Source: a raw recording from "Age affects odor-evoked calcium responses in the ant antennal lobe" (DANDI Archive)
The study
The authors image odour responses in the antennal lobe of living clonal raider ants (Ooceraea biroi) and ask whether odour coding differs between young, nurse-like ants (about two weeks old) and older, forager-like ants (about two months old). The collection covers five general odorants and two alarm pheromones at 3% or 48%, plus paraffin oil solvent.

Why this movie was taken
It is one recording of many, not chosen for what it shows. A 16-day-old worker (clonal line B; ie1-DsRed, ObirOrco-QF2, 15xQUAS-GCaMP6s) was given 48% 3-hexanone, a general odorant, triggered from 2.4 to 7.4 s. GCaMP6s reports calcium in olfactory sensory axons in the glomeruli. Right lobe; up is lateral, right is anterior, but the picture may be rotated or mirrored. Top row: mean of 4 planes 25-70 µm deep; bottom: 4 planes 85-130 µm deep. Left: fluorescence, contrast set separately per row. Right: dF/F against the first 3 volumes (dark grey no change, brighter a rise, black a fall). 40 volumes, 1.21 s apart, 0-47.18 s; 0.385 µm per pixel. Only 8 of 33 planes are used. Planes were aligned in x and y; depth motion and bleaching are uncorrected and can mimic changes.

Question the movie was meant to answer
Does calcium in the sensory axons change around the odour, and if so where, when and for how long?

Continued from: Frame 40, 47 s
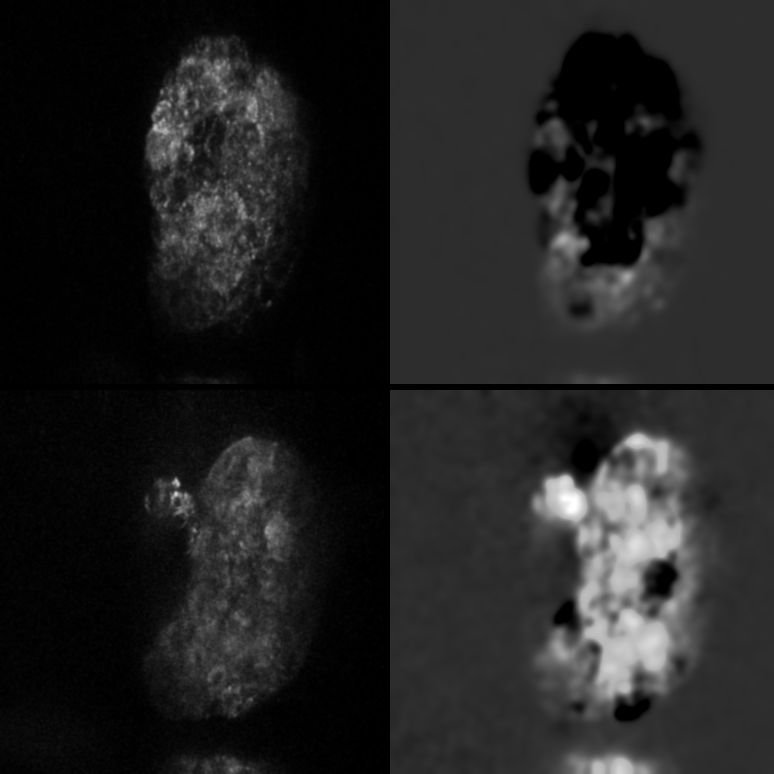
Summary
In the antennal lobe, Orco-expressing sensory axons deliver odour signals to glomeruli. Receptor activation in the antenna drives spikes, which admit calcium to the terminals and trigger transmitter release; GCaMP6s follows that calcium. Before the pulse, the axons showed only weak, patchy fluctuations. At about 4 s one deep anterolateral patch led, and at 5 s calcium rose across most of the deep lobe within one volume. Shallow axons followed closely, first in medial and marginal patches (5-6 s), then more widely by 7 s. Neuropil that is probably the opposite lobe also responded.

Calcium kept rising after the pulse ended at 7.4 s. It peaked near 8-10 s in the shallow lobe (about 1.9 times baseline) and 10-11 s in the deep lobe (about 4.8 times). The average rise fell to half by about 21 s and 30 s respectively. The deep signal separated into glomerulus-sized peaks as it fell and was still more than half above baseline at 47 s. Within the shallow lobe, medial patches lasted longest, while lateral and central areas fell below baseline. Outlines that came into and out of view at 2, 25, 31 and 40 s point to movement in depth, so those losses are not reliable evidence of inhibition.

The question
Yes: calcium clearly rises around the odour, near baseline at 0 s, possibly starting at 4 s, broad in deep axons by 5-6 s and widespread in shallow axons by 7 s. The deep response is strongest and outlasts the recording, so its full duration is unknown. Shallow medial patches also stay raised, but the ending of the shallow response elsewhere is confounded by drift and bleaching. In a recording of this ant given 48% 4-methyl-3-heptanol, fluorescence fell by about a fifth to a quarter without any lobe-wide response, so much of the final shallow deficit (about a third) needs no inhibition.

A second 3-hexanone trial in the same ant gave the same broad, long deep rise. The 4-methyl-3-heptanol recording showed one strongly brightened medial glomerulus and little else in this lobe. Airflow is therefore unlikely to explain the breadth, although no solvent trial was available here. Glomeruli can be ranked only roughly, because planes are averaged, the tissue moves, scattered light may spread and the dF/F display saturates.

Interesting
1. The weak anterior patch overlies a deep glomerulus that was conspicuously bright at rest and later no longer stands out. Its fluorescence still rose to about 2.7 times baseline by 11 s and ended about 30% below. The same place dimmed by about 40% in the 4-methyl-3-heptanol recording without rising. High resting fluorescence, drift out of the plane and bleaching are therefore likelier than suppression. Confidence in suppression is very low; track the glomerulus in the full 33-plane stack with a structural marker.

2. The first deep patch, at 4 s, also led in the second 3-hexanone trial of this ant, in almost the same place, and did not rise to 4-methyl-3-heptanol. Its axons may carry an especially sensitive receptor for this odour, or the odour may reach their sensilla first. Confidence that it is a real early responder is fairly high; lower doses should isolate it.

3. Deep axons reached half their peak about 0.7 s before shallow ones (5.3 and 6.0 s), which is less than one 1.21 s volume. Scan order alone could supply part of that, about 0.4 s if planes are taken in sequence from the surface. Confidence in a biological delay is low; correct for plane timing or reverse the scan.

4. The deep response is strikingly broad and long. Two other ants given the same dose also responded broadly in the deep planes, but less strongly (peaks near 2.7 and 3.0 times baseline) and were close to baseline by 47 s. Strong odour may recruit many receptors and linger, and scatter may inflate the spread. Confidence is fairly high for persistence in this ant, low for true breadth; measure odour with a photoionisation detector, record antennal spikes, and add solvent and several doses.

